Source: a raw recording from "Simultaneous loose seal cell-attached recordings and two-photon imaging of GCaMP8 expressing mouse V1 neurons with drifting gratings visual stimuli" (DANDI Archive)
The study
The authors compare green calcium sensors (jGCaMP8s/m/f, jGCaMP7f, XCaMP-Gf), delivered by AAV to layer 2/3 neurons of mouse primary visual cortex, by imaging fluorescence while recording one neuron's action potentials with a loose-seal pipette.

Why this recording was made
It is one of many sensor tests, not chosen for what it shows. Sensor jGCaMP7f; lightly anaesthetised male mouse, logged depth 112 µm. Top: fluorescence (fixed contrast). Bottom: same field, dF/F against each pixel's 25th percentile in this clip, black -9.5% to white +353.4%, extra smoothing. The recorded pyramidal neuron is about 41% from left, 52% from top of each panel. Two-photon, 122 Hz, 30 raw frames averaged per frame (about 0.25 s), so single-spike timing is blurred; 0.42 µm pixels; 0 to 59.52 s. Authors' motion correction; no bleaching correction. Full-field gratings (1 Hz) last 2 s, every 4 s from 1.7 s: 90, 45, 315, 0, 270, 0, 315, 135, 135, 315, 0, 225, 180, 0, 45°. Approximate pipette spikes (s): 0.0, 0.9 (4), 1.4, 4.7 (2), 7.8-8.1 (7), 9.3-9.5 (12), 11.7 (2), 16.8-17.0 (2), 17.6 (4), 20.2 (4), 21.9 (3), 23.0-23.2 (6), 23.5, 24.5, 29.1 (4), 36.4, 36.7, 40.2-40.4 (4), 45.4, 49.1-49.4 (3), 52.4.

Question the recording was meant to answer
How quickly and sensitively does the sensor's fluorescence report action potentials, and how does fluorescence across the field relate to the gratings?

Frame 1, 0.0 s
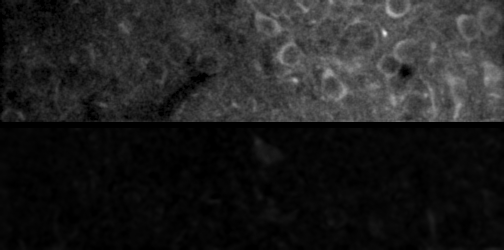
This is layer 2/3 of mouse visual cortex, where pyramidal cells, and probably some interneurons, sit in a felt of dendrites and axons. AAV made these cells express jGCaMP7f. When a spike opens voltage-gated calcium channels, calcium binds the sensor's calmodulin domain and fluorescence rises, then falls as calcium is cleared and the sensor releases it. The sensor stays largely in the cytoplasm, so somata appear as bright rings around dark nuclei. Labelling is stronger on one side of the field, probably because of uneven viral expression. The recorded neuron is a faint ring at the tip of a dark diagonal track that is probably the unlabelled pipette, while the compact dark hole among the brighter cells may be a vessel. Drifting or not, the gratings should drive cells according to their orientation preference, and the pipette gives the true spike times for one of them.

No grating has appeared yet, and the network is mostly quiet: dF/F is near baseline almost everywhere. The exception is a tapered soma, up and to one side of the recorded cell, which is weakly raised with its proximal process, probably from recent spontaneous firing. The recorded neuron fires about one spike here, yet its soma shows no clear rise.

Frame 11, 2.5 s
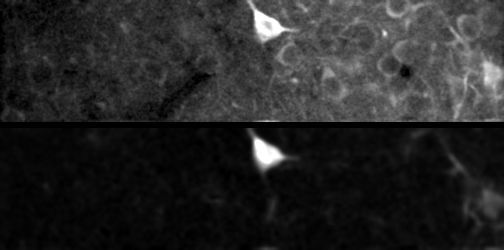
The 90° grating, on since 1.7 s, is followed within about half a second by strong bursts in two neurons. The tapered neuron's weak early signal had faded and it stayed near baseline until at least 2.0 s, but it is loaded at 2.2 s and reaches the top of the dF/F scale by 2.5 s. The neurites leaving it light up too, as expected if back-propagating spikes open calcium channels there. The cytoplasm outshines the nucleus, as a largely nucleus-excluded sensor should. A neuron at the far edge peaks at 2.2 s and is already declining at 2.5 s, while fine branches beside it are active. Visual drive is plausible for both, but one trial cannot separate tuning from coincidence, and the edge neuron had also risen at 1.2 s, before the grating, so its firing is not purely visual.

The recorded neuron's four-spike burst at 0.9 s gave a modest somatic rise, visible by 1.0 s and mostly gone by 2.0 s as calcium was cleared. Several long neurites also lit at 1.0-1.5 s, perhaps in shared spontaneous activity. The pipette logs no spikes during this grating so far, and the soma stays dim.

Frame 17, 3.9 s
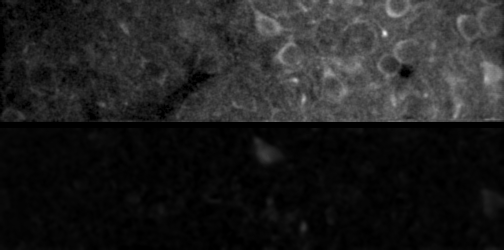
The tapered neuron's burst is over and its calcium is being cleared. Its soma falls well below the top of the dF/F scale by 3.0 s, brightens slightly at 3.2 s as its proximal process reappears, then declines to a weak remnant by 3.9 s, just after the grating ends. The small rebound probably marks a few extra spikes; they might follow the 1 Hz grating cycle, but one weak bump cannot show this. Its thin side neurite fades sooner than the soma, as expected where high surface-to-volume ratio speeds calcium extrusion. Because the peak was clipped and spiking probably resumed, this is not a clean measure of sensor decay.

The edge neuron also sinks but stays slightly raised. A branched neurite beside it lights briefly at 3.2 s, and a process on the dimmer side at 3.4-3.7 s, suggesting separate brief activity in different cells. The recorded neuron fires no spikes in this interval and stays dim, so its 90° trial shows no response so far.

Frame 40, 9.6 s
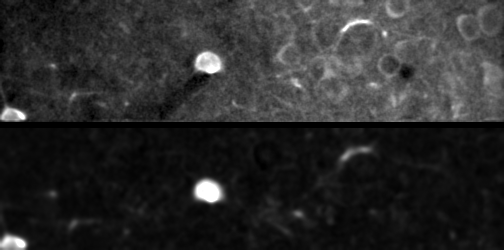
The recorded neuron now carries a large calcium load from its 12-spike burst at 9.3-9.5 s: its soma is rising at 9.3 s and reaches the top of the dF/F scale at 9.6 s. This burst precedes the 315° grating (onset 9.7 s), so it is not a response to it. A neuron at the dimmer edge and several neurites light up with it, suggesting a shared spontaneous volley, plausibly an up state under light anaesthesia. One bright arc lies along a large dim soma but continues past it on both sides, so it is probably another cell's dendrite.

Earlier bursts in the same cell give a first scale for the sensor. Two spikes at 4.7 s produced only a faint rise, gone by 5.9 s. Seven spikes at 7.8-8.1 s, just after the 45° grating ended, raised the soma sharply to about 140% dF/F at 8.1 s without clipping; this roughly halved by 8.4 s and left a modest signal at 8.6 s. Larger bursts therefore load much more calcium, although clipping hides the full size of the 12-spike response. The 45° grating evoked no strong response in any cell, and the tapered neuron had returned to baseline.

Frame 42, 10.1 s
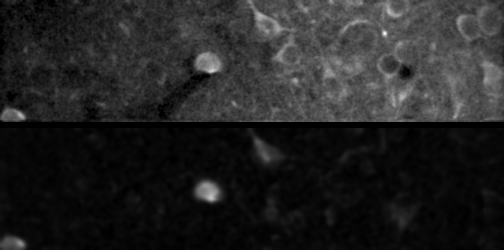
The recorded neuron is clearing the calcium from its 12-spike burst. Most of its soma leaves the top of the dF/F scale by 9.8 s, and it falls to an intermediate level by 10.1 s. The pipette logs no spikes after 9.5 s, so this fall reflects calcium extrusion and buffering plus jGCaMP7f's own release of calcium. The clipped peak still prevents a half-decay estimate. The edge neuron declines alongside it, and the curved dendrite fades sooner, consistent with faster clearance in a thin process.

As that volley ends, a different set of cells becomes active. The tapered neuron, at baseline at 9.6 s, rises faintly by 9.8 s and clearly by 10.1 s, including its proximal process. A neuron beside the probable vessel also rises weakly by 9.8 s, without growing further. Both follow the 315° onset at 9.7 s, so a visual response is plausible, though spontaneous firing remains possible. If visual, the tapered neuron is not selective for 90° alone.

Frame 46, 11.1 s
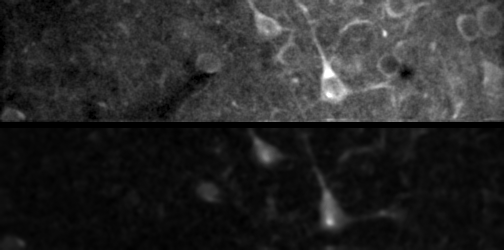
A second pyramidal-shaped neuron, between the tapered cell and the probable vessel, is now probably firing a burst. By 10.8 s its long, probably apical dendrite and soma are raised; by 11.1 s the soma and dendrite base are much brighter and a side dendrite is visible. Its dendrite is already clear while the soma is weak, as expected if thin processes fill with calcium faster, but these averages cannot show where spikes began. It starts about 1.1 s into the 315° grating, so drive by the second 1 Hz cycle is possible, but so is spontaneous firing.

The tapered neuron rises again at 10.3 and 10.8 s, dipping between, probably separate spike bouts. Their roughly half-second spacing does not support simple once-per-cycle locking.

The recorded neuron logs no spikes and keeps clearing calcium: its unclipped signal falls by about half between 10.1 and 10.6 s. The curved dendrite brightens again at 11.1 s without it, so their earlier coactivation was not fixed.

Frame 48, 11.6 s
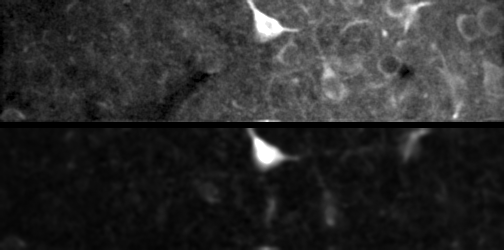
The tapered neuron now fires what is probably its strongest burst of the 315° trial. Its soma climbs steeply to the top of the dF/F scale by 11.3 s and is more widely saturated at 11.6 s, with its proximal process and side neurite loaded too. Renewed spiking must be outpacing calcium clearance. Strong responses during both 90° and 315° make visual drive more plausible, but this one peaks at least 1.6 s after onset, versus about 0.8 s for 90°, so spontaneous firing remains possible.

The second pyramidal neuron's burst was brief. Its soma and dendrites drop sharply by 11.3 s, leaving a weak remnant, so the two neurons are not simply firing together.

A branched neurite beyond the curved dendrite and a short neurite below the tapered neuron brighten by 11.3 s and stay raised; their parent cells cannot be traced. The curved dendrite peaks then and fades. The recorded neuron approaches baseline, with no visible response yet to its two spikes near 11.7 s.

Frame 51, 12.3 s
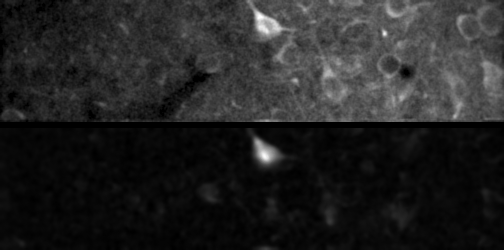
The tapered neuron stops bursting as the 315° grating ends at 11.7 s, and calcium clearance takes over. Its soma is still largely saturated at 11.8 s, falls clearly by 12.1 s and by a similar step again by 12.3 s, a smooth decline that needs no further spikes. Its side neurite nearly disappears while the soma stays bright, again fitting faster extrusion from a thin process. Loss of visual drive is a plausible cause, but one offset cannot establish it.

The recorded neuron's two spikes near 11.7 s now register: its ring brightens modestly at 11.8 s, then weakens by 12.1 s and is close to its earlier faint level by 12.3 s. Because the increase sits on residual calcium from the 12-spike burst, its size is not a clean two-spike response.

The second pyramidal neuron and its dendrite rise slightly at 11.8 s, probably from a few spikes, then fade. The branched neurite and the short neurite are mostly cleared too, so activity is subsiding across several cells.

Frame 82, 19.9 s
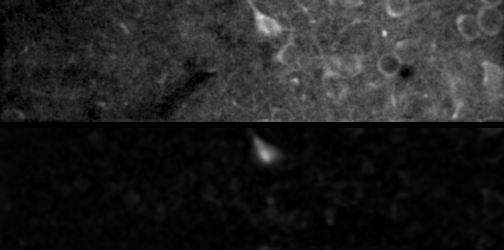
The tapered neuron keeps firing in bouts, some during gratings and some without one. It largely clears its 315° calcium by 13.8 s, then rises within about 0.3 s of the 0° onset (13.7 s), peaks near 14.3 s at a little over 200% dF/F and rebounds at 15.0 s before returning near baseline by 16.2 s. Drive by 0° is plausible. By 17.0 s, with no grating on, its soma, proximal process and side neurite are loaded again; the signal climbs to its highest at 17.7-18.0 s, around the 270° onset, then falls and flares again at 19.4 s. That bout therefore began before 270°, although the late flare could be visual.

A short process on the dimmer side flares at 15.0-15.2 s. A compact spot beside the tapered neuron flares from 17.5 to 18.0 s and is nearly gone by 18.7 s, probably a bouton or a neurite crossing the plane.

The recorded neuron rises faintly after two spikes at 16.8-17.0 s and clearly at 17.7-18.0 s after four at 17.6 s, with most of that cleared by 18.7 s. It logged no spikes during 0° or 270°; its bursts have so far fallen mostly between gratings, perhaps from grating suppression, or by chance.

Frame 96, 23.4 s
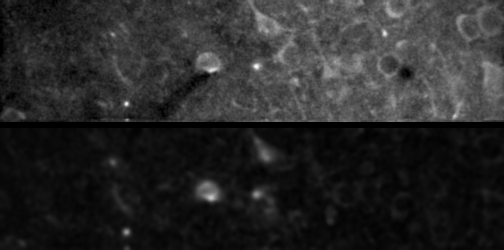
The recorded neuron now gives the cleanest view so far of the sensor following spike number. Its ring brightens moderately by 20.4 s after four spikes at 20.2 s, about as much as after the four at 17.6 s, less at 22.1 s after three at 21.9 s, and most strongly by 23.4 s, after six. None of these responses saturates. Six spikes give roughly twice the four-spike rise and three about 60% of it, so the signal grows somewhat faster than spike count; in cerebellar axons jGCaMP7f also sums closely spaced spikes more than linearly (PMC12045362). The four-spike signal is largely cleared within a second.

The last two bursts fall within the second 0° trial, though the first 0° trial evoked no spikes; this weakens the grating-suppression idea and argues against reliable 0° drive.

The tapered neuron flares again at 20.4-20.7 s, after 270° ends, clears to near baseline by 22.9 s, then rises again with the recorded cell at 23.1 s, suggesting shared network activity. Two compact spots, probably boutons or crossing neurites, brighten by 22.1 s. Their absence at 20.4 s argues against their simply following the recorded neuron's spikes.

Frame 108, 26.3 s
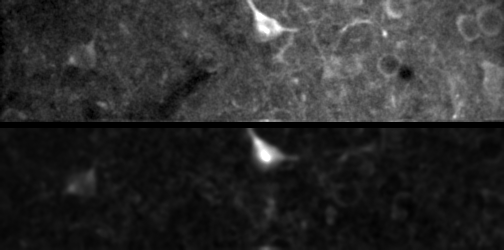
The network falls quiet after the second 0° trial, then the second 315° grating (onset 25.7 s) is followed by strong firing in the tapered neuron. Near baseline at 25.3 s, its soma and proximal process are raised by 25.8 s and reach the top of the dF/F scale by 26.1-26.3 s, with the side neurite loaded. The first 315° trial also drove it to saturation, though about a second later, so repeated visual drive is more plausible. However, the rise by 25.8 s is so close to onset that averaging cannot exclude spiking that began earlier.

A pyramidal-shaped neuron on the dimmer side also rises abruptly at 25.8 s and holds nearly the same level at 26.3 s, so it is probably still firing. The curved dendrite brightens again at 26.1-26.3 s, as it did during the first 315° trial.

The recorded neuron clears most of its six-spike calcium by 24.3 s despite another spike at 23.5 s. Its lone spike at 24.5 s adds a small rise at 24.6 s, lost by 25.1 s, but this sits on residual calcium. It logs no spikes during 315° so far. The compact spot beside it peaks at 23.9 s as its soma falls, further evidence that they are active independently.

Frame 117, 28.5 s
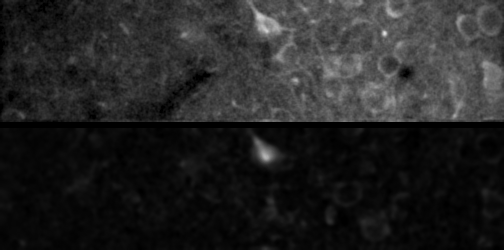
The tapered neuron fires in repeated bouts through the second 315° trial rather than one sustained burst. Its soma drops from saturation by 26.6 s, saturates again at 26.8-27.1 s, falls by 27.5 s, then climbs to a third peak near 28.0-28.3 s before clearing. The peaks, roughly a second apart, could reflect the 1 Hz grating cycle, but the third comes after the grating ends at 27.7 s, so intrinsic bursting or a network rhythm may contribute.

The dimmer-side pyramidal neuron dips at 26.8 s, brightens again to its highest level at 27.3 s, then fades to near baseline by 28.5 s. Its firing spans the grating, so it may be responding to 315°.

A round neuron below the probable vessel lights abruptly at 28.0 s, along with a few neurites, and has faded substantially by 28.5 s. Its brief burst could be an offset response or spontaneous.

The recorded neuron logs no spikes and stays dim, giving no evidence for 315° drive in this trial.

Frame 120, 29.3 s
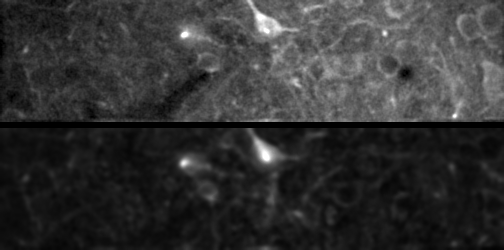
A network-wide volley has probably erupted between gratings, about 1.6 s after 315° ended and before 135° begins at 29.7 s, so neither grating directly explains it. The tapered neuron declines to 28.8 s and roughly holds at 29.0 s, then returns to saturation at 29.3 s with its proximal process and side neurite loaded. A compact structure with a tapering tail near the recorded neuron flares in the same step, as do scattered neurites, and the surrounding neuropil brightens with them, as expected if many axons and dendrites are active together. Neighbouring outlines stay in the same focal plane, so these neurites are lit by calcium and did not simply drift into view. One faint neurite at the dimmer edge is already visible at 29.0 s, so recruitment may have been staggered. As at 9.6 s, an up state is plausible.

The recorded neuron anchors the volley: its four spikes near 29.1 s raise its ring moderately by 29.3 s, similar in delay and strength to the four-spike responses at 17.6 and 20.2 s. The round neuron below the probable vessel fades further by 28.8 s and does not visibly rejoin.

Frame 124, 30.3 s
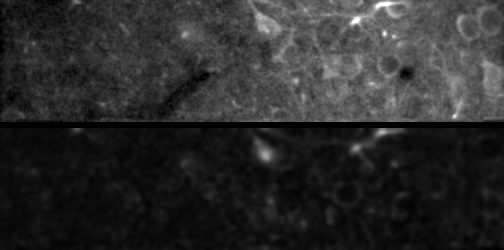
The between-grating volley is dying away while, after the 135° onset at 29.7 s, a different neuron probably starts to fire. A branched process between the tapered neuron and the probable vessel appears at 30.0 s and is strongly loaded by 30.3 s, including a thicker node and a long, thin branch toward the tapered cell. Drive by 135° is plausible, but one trial cannot establish it, and the parent cell cannot be identified.

The tapered neuron dips slightly at 29.5 s, then brightens again by 29.8 s with its side neurite reloaded, so it probably fired a further bout. Its soma is still strongly loaded at 30.0 s and falls clearly by 30.3 s.

The recorded neuron logs no more spikes and clears its four-spike calcium at its usual pace, losing more than half of the rise by 29.8 s and about three quarters by 30.0 s. The compact tailed structure stays at its peak at 29.5 s and fades later, suggesting separate or longer activity. A straight neurite and a compact spot light only at 29.5 s, adding to the evidence for staggered recruitment.

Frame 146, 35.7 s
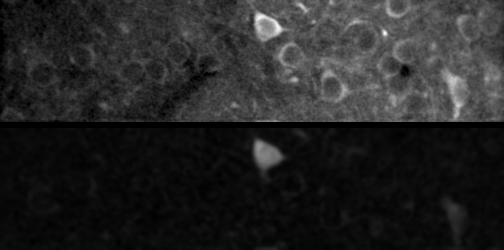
The second pyramidal neuron fires again during the first 135° grating (29.7-31.7 s): its apical dendrite and soma load at 30.5 s, peak at 30.7 s and fade from 31.0 s. It burst during 315° too, so it is not tied to one direction. The branched process stays loaded through 31.2 s and fades by 32.0 s. The tapered neuron rebounds at 30.7 and 31.2 s, so it kept firing during 135°, though its bout began earlier.

Between gratings, the tapered neuron climbs to a peak near 33.4 s while a neuron near the dimmer edge peaks at 33.0 s. That neuron is separate from its neighbour that fired during 315°, which joins only weakly at 33.2 s. A shared spontaneous volley is plausible. The dimmer-edge neuron rises again at 34.2-34.4 s, after 135° returns at 33.7 s.

From about 34.7 s the focal plane shifts over roughly 2 s, bringing many somata into view. The tapered neuron still peaks at 34.9 and 35.7 s, and the curved dendrite flares at 34.7-34.9 s; such abrupt, cell-specific rises are probably real calcium. The recorded neuron's ring reappears without logged spikes, a refocusing effect. An elongated neuron beyond the vessel is ambiguous. Neither the second pyramidal burst nor the branched process visibly repeats in the second 135° trial.

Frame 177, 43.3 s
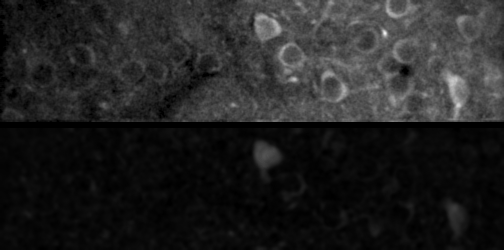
The tapered neuron's link to 315° now weakens. Its calcium falls to near baseline by 37.9 s and stays there throughout the third 315° trial (37.7-39.7 s). It then fires between gratings, starting at 40.3 s together with the recorded neuron, the dimmer-edge neuron and the elongated neuron, probably another shared volley. It saturates at 41.3-41.6 s, just before the 0° onset at 41.7 s, and rebounds at 42.3-42.5 s during 0°, so the grating could only have added to a bout already under way. Its nucleus fills more slowly than its cytoplasm: the nuclear rise is under half the cytoplasmic one at 40.3 s but nearly matches it by 43.3 s as both decline, as expected if calcium enters through nuclear pores. In hippocampal neurons somatic calcium does enter the nucleus (PMC1950097).

The elongated neuron beyond the vessel peaks near 37 s, dips, rises again by 40.3 s, then fades while the plane is stable, so these changes are real calcium, on its own schedule. A long neurite flares only at 39.4 s.

The recorded neuron shows no clear rise after single spikes at 36.4 and 36.7 s. Four spikes at 40.2-40.4 s brighten its ring at 40.3-40.6 s, about half as much as four spikes did before the focal plane changed.

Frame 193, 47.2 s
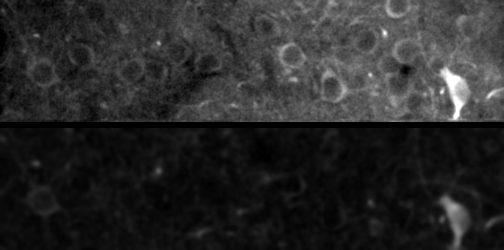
The elongated neuron beyond the vessel has probably fired a strong burst during the 225° grating (onset 45.7 s). It rises slightly at 45.5 s before the grating, sinks to its lowest by 46.5-46.7 s, then climbs at 47.0 s and is heavily loaded by 47.2 s, with thin processes visible near its soma. Drive by 225° is plausible, but the response appears more than 1 s after onset, in one trial, and the cell also fires without it. A ring at the dimmer edge begins to brighten at 47.2 s; neighbouring outlines stay in the same plane, so both it and the new processes probably report real calcium.

The tapered neuron clears its calcium: its signal drops by more than half by 44.0 s, with nucleus and cytoplasm falling together, and its normally dim nucleus stands out again by 44.5 s, so the nuclear filling was transient. A round neuron at the field's edge, near the vessel, lights only at 44.5 s with scattered neurites, between gratings, so it is probably spontaneous.

The recorded neuron shows no clear rise after its single spike at 45.4 s; a bright spot below it near 45.5 s cannot be assigned to it.

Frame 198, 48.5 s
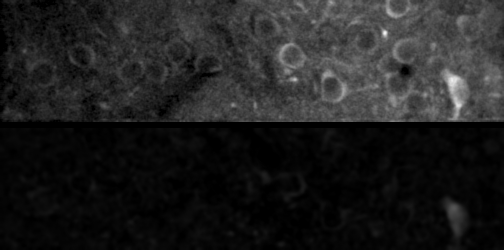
The elongated neuron beyond the vessel stops firing strongly and clears its calcium as the 225° grating ends at 47.7 s. Its soma stays heavily loaded at 47.5 s, then declines smoothly, losing about half of its rise in roughly 0.5 s and most of it by 48.5 s, without visible rebounds. Thin processes around it have nearly vanished by 48.0 s, as expected if high surface-to-volume ratio speeds extrusion. Withdrawal of visual drive fits this timing but remains unproven.

The pyramidal-shaped neuron at the dimmer edge peaks at 47.5 s, its cytoplasm a bright ring, and reveals a long process, probably its apical dendrite, while nearby outlines barely change. It is already fading at 47.7 s and is near baseline by 48.2 s, suggesting a brief burst late in 225°. It occupies the place of the dimmer-edge neuron that fired between gratings at 33.0 s, so it is probably the same cell and does not need this grating to fire.

The recorded neuron logs no spikes and shows no clear calcium rise, so 225° gave no evidence of driving it.

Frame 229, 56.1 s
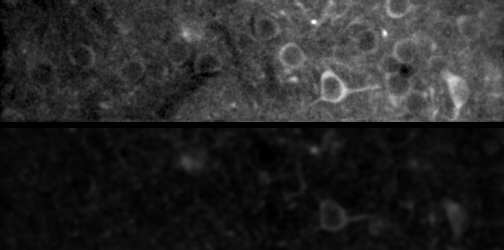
A volley between gratings opens this interval. At 48.9-49.4 s the edge neuron flares with its branches, the elongated neuron beyond the vessel rises again and the round neuron brightens slightly. The recorded neuron joins with three spikes at 49.1-49.4 s, which brighten its ring a little at 49.4 s, about half as much as three spikes did before the focal plane changed. A shared spontaneous volley is plausible.

The 180° grating (49.7-51.7 s) then coincides with a burst in two neurons between the recorded cell and the vessel. The pyramidal-shaped one is rising by 50.7 s; by 50.9 s it has filled its soma, probable apical dendrite and a thin basal process, and the round one beside it is a loaded ring. Both are nearly cleared by 52.1 s. Visual drive is plausible, but it is one trial. By 56.1 s, just after the 0° grating, the pyramidal-shaped cell alone is moderately raised, so the two are not locked together.

The tapered neuron rises briefly at 52.4 s, as the recorded neuron fires one spike without a clear rise. The elongated neuron rises from 53.4 s, before 0° begins, so that grating did not start its bout. A thin process beside it flares at 54.8-55.1 s. The recorded neuron logs no spikes during 180° or 0°.

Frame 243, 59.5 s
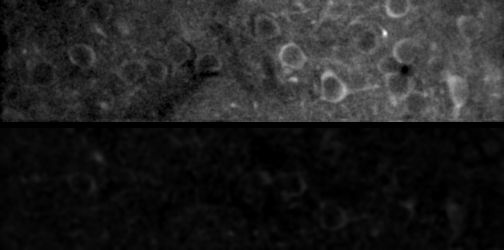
The field mostly falls quiet, then one round neuron on the dimmer side probably fires a brief burst during the second 45° grating (onset 57.7 s). Its cytoplasm is near baseline at 57.8 s, brightens as a clear ring by 58.3 s and is almost cleared by 59.0 s. Neighbouring somata hold their outlines, which favours real calcium over movement. Visual drive is plausible, but no strong response was seen in the first 45° trial, so this could be spontaneous. A compact process near it lights only at 59.5 s, on a separate schedule.

The pyramidal-shaped neuron beside the round cell clears most of its calcium between 56.1 and 56.6 s, so its bout around the end of 0° was short. The elongated neuron beyond the vessel sinks slowly and does not rise with 45°.

The recorded neuron logs no spikes and shows no clear rise, so neither 45° trial gives evidence of drive during the grating. The clip ends before this grating does, so whether the post-45° burst near 8 s would repeat stays untested.

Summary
Layer 2/3 neurons turn spiking into calcium entry; jGCaMP7f binds that calcium and brightens, then dims as the cell clears it. Activity came as brief, staggered bursts. The tapered neuron fired most, peaking during 90° (2.5 s), 315° (11.6, 26.3 s) and 0° (14.3 s), but also between gratings (17.0-17.5, 29.3, 33.4, 41.3 s); after 43 s it was nearly silent. A pyramidal neuron near the probable vessel loaded its soma and dendrites at 11.1 s and again during 135° at 30.7 s; probably the same cell fired during 180° at 50.9 s with a round neighbour. The elongated neuron beyond the vessel burst during 225° (47.2 s). Several neurons and neurites lit together near 9.6, 29.3, 40.3 and 49.2 s, between gratings, probably shared spontaneous volleys. The recorded neuron was brightest after its 12 spikes at 9.3-9.5 s. Thin processes often faded before somata, consistent with faster calcium extrusion. The focal plane drifted slowly over the first 12 s and shifted sharply at 34.7-36.6 s, so signals before and after are not directly comparable. By 59.5 s the field was mostly quiet.

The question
Partly. In the recorded neuron fluorescence rose within about one or two averaged frames of each burst of three or more spikes. Before the plane shift, four-spike bursts gave similar rises (1.0, 17.7-18.0, 20.4, 29.3 s), three spikes about 60% as much, six about twice and seven nearly three times as much, somewhat steeper than spike count; twelve clipped. This agrees with the more-than-linear summation reported for jGCaMP7f in cerebellar axons (PMC12045362). After the shift, four (40.3 s) and three spikes (49.4 s) gave about half the earlier rises, more likely from a different slice through the soma than from a changed sensor. Two spikes gave small rises; single spikes gave no clear rise except a small one at 24.6 s on residual calcium. After the 12-spike burst, signal roughly halved between 10.1 and 10.6 s. Averaging and clipping prevent true rise times or a detection threshold. For gratings, some bursts coincided (2.5, 11.6, 14.3, 26.3, 30.7, 47.2, 50.9 s), but spontaneous firing and few repeats leave orientation tuning unproven.

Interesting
First, the recorded neuron fired only about 10 of roughly 65 spikes clearly within gratings, all in the second of four 0° trials, although gratings filled about half the clip. Sliding its spike train against the grating times gives so few in only about 1-2% of shifts. Gratings may suppress it, perhaps through surround inhibition. This is not general, since in another jGCaMP7f recording a neuron fired mostly during gratings. Confidence is low to moderate, because a few bursts dominate the count; many randomised trials of varied size with whole-cell recording would test it.

Second, the tapered neuron saturated in two 315° trials yet stayed at baseline throughout the third (37.7-39.7 s), although it remained in view and saturated at 41.3 s. Brain state or adaptation could gate its response, or the first two could be coincidence. Confidence is moderate that the response was absent and low on why; repeated 315° trials with local field potential and pupil tracking would help.

Third, that neuron's nucleus lagged its cytoplasm: its rise was under half the cytoplasmic one at 40.3 s and nearly equal by 43.3 s. Sustained firing may drive calcium into the nucleus, where it can influence transcription; calcium is known to enter the nucleus of hippocampal neurons during somatic rises (PMC1950097). Out-of-plane cytoplasm alone should not change the ratio over time, but confidence is moderate because the peak was clipped; a nuclear-targeted sensor with fast volumetric imaging would distinguish these.

